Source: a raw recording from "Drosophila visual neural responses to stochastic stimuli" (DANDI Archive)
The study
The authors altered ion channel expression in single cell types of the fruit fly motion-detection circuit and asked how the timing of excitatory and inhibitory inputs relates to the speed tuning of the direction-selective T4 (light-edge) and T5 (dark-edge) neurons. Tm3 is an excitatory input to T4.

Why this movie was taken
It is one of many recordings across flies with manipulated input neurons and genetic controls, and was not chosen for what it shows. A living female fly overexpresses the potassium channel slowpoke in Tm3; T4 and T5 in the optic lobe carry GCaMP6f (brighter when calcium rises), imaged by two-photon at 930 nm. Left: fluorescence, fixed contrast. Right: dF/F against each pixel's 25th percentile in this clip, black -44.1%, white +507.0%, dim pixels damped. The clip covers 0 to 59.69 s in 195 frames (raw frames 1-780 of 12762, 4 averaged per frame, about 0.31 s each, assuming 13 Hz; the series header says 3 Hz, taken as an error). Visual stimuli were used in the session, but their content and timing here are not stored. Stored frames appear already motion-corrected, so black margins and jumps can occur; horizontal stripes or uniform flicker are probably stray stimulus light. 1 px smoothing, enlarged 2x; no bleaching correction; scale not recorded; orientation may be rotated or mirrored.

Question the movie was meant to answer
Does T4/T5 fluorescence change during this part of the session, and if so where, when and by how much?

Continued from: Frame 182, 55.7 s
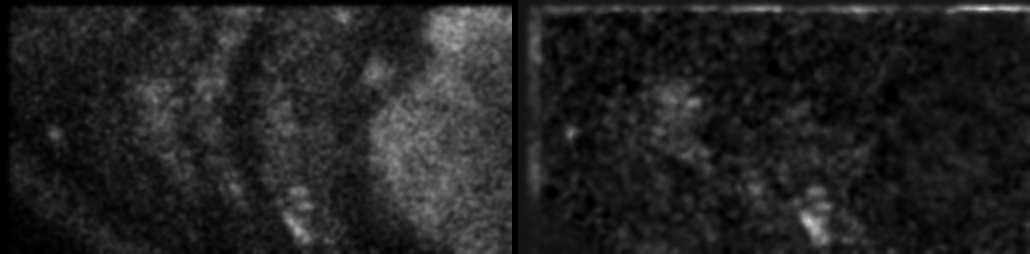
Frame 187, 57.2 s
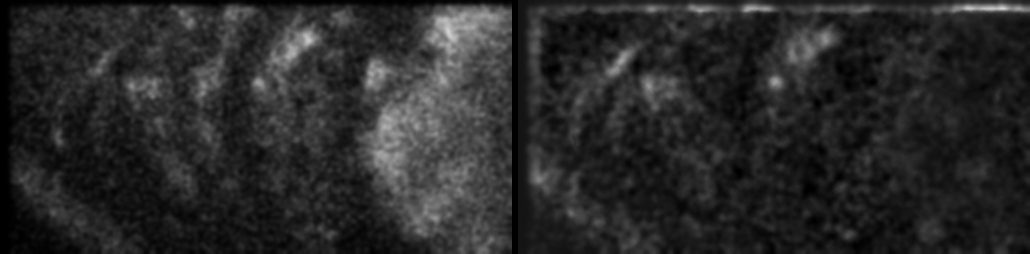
T4/T5 activity passes up the inner band while the outer band stays active, as retinotopic columns driven in turn would show. The lower group weakens by 56.0 s and is faint by 56.3 s, when the inner band's middle part rises diffusely to perhaps 200% dF/F. The active zone is higher still at 56.6 s, lies in the upper part by 56.9 s, and forms a compact group nearer the top by 57.2 s. Outer-band processes brighten at 56.0 s and spread at 56.3 s; their lower part fades by 56.9 s, while the upper part stays raised by about 50%.

The steady progression along the inner band from 55.7 to 57.2 s remains after in-plane shifts are corrected, and no single change of focus would produce it over five frames. It therefore supports a travelling calcium response, probably to a moving edge. The background brightens over the same second, probably stray stimulus light from a brightening screen, which would favour T4, though the cells are not identified.

The tissue is displaced during this interval: the patch beside the expanse gains a dark flank and the corner band enters. At 57.2 s an oblique outer strand appears within one frame as that patch sharpens, so refocusing probably contributes to this strand.

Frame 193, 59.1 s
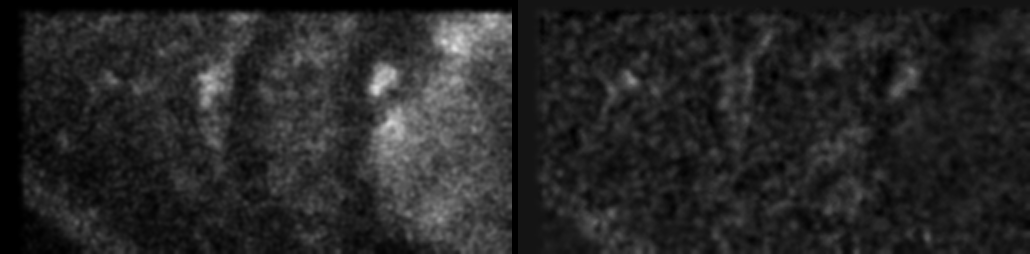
T4/T5 processes finish the response that began at 55.4 s and are back near resting calcium by 58.2 s. The compact group high in the inner band narrows to an oblique line of foci at 57.5 s, stays raised at 57.8 s, and vanishes in the next frame together with the oblique outer strand. The slow decline over three frames fits calcium entry easing and GCaMP6f decaying. The abrupt final loss may still include a small focus change, since the tissue keeps shifting.

The bands stay visible with little dF/F at 58.2 and 58.8 s, which shows resting fluorescence. At 59.1 s the outer-band patch and the patch beside the broad expanse look bright. Their average rise is about 40%, although displayed dF/F is patchy because the tissue has moved, and the expanse's border is redrawn in the same frame; a shift of plane or the first stage of another response could explain it. A small forked process on the outer strand and a faint, diffuse lower inner-band rise could also be a new onset, but one frame cannot confirm it.

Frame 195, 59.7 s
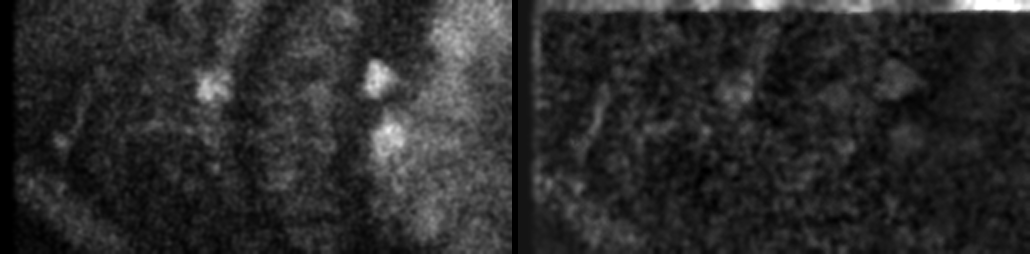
Most T4/T5 processes end the clip near resting calcium, while two compact patches brighten. The faint lower inner-band rise does not grow. The forked process on the outer strand becomes a short arc and then, by 59.7 s, a thin line lower down with only weak dF/F. A neurite cut at successive depths would look like this, whereas calcium entry would brighten it without redrawing it.

The outer-band patch compacts and reaches about 70% above rest, and the patch beside the broad expanse about 60%, as the patch on the expanse's border sharpens. A shift of plane would do this, but so would the start of a response: the background is again bright, probably from stray stimulus light, and four other flies of the series are beginning strong responses at 59.4–59.7 s. The clip stops too soon to tell. The strong signal along the top edge comes from the movement of the frame margin.

Across the minute, these neurons responded in brief, local episodes that fall near rises and falls of the background light, and several times the activity travelled along the bands. Peak sizes remain uncertain, and slowpoke's effect on timing cannot be judged without the exact stimulus and matched controls.

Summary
T4 and T5 compute the direction of moving light and dark edges from differently timed inputs, and GCaMP6f reports the calcium that enters when they depolarise. Slowpoke in Tm3 probably alters the timing of T4's excitation. Over this minute the neurons mostly sat near resting calcium and responded in brief, local episodes. Activity moved from the lower to the upper end of both bands at 7.4–8.6 s, and both bands and two compact patches were active around 12 s. The lower bands responded for about a second from 20.9 s, and both bands from 24.0 to 25.5 s. The largest response ran down both bands from 32.6 to 33.8 s, saturating the upper outer band. The lower inner band rose at 36.0 s and faded over about 2 s. The tops of the bands responded at 44.9–46.2 s, the lower inner band at 48.6–50.5 s, and activity passed up the inner band at 55.4–57.8 s. The imaged plane shifted repeatedly, which inflated some compact peaks and caused some abrupt losses.

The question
Yes. T4/T5 fluorescence changes in short episodes confined to patches of the curved bands, with local peaks of roughly 200–400% dF/F after in-plane shifts are corrected, and at least that where the outer band saturates at 33.2–33.5 s. The broad expanse changes by about 20% at most, apart from its slowly varying patches. Most episodes are probably stimulus-driven. The dimmest tissue brightens at about 7, 32 and 56 s and dims at about 22 and 45 s, probably from stray stimulus light, and responses cluster around these changes. Flies of other genotypes respond in the same windows: four others near 12, 33 and 59.5 s, and three near 24 and 46 s. The exact stimulus is not stored, the plateaus in the compact patches at 10–15.7 and 36–40 s remain ambiguous, and nothing here isolates what slowpoke does.

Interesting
Activity travelled along the bands, up at 7.4–8.6 and 55.4–57.5 s and down at 32.6–33.8 s, in parallel in two bands at the first and last of these times. An edge crossing retinotopic columns, reversed in direction between presentations, would do this. Other flies of the series show similar travelling activity, including down the bands near 34 s. Confidence is good that the activity travels, moderate that edges cause it. Aligning the frames with the stored stimulus and mapping receptive fields would test it.

Rising background light would suit bright edges and T4, falling light dark edges and T5. This is a guess: the signal does not separate the two cell types. T4- or T5-specific drivers with light and dark edges at set speeds would settle it, and comparing response onsets with genetic controls at matched retinotopic positions would show whether slowpoke in Tm3 shifts T4's timing.

The lower inner-band processes were recruited repeatedly (about 7.7, 20.9, 24.9, 36.3, 49 and 55.7 s), so they probably view a part of the visual field that the stimulus often crosses. The broad expanse, bright at rest yet nearly unresponsive, could contain cell bodies, unstimulated neuropil or autofluorescent tissue. I am confident of its weak dF/F, not its identity. A nuclear marker and GCaMP-free controls would help.

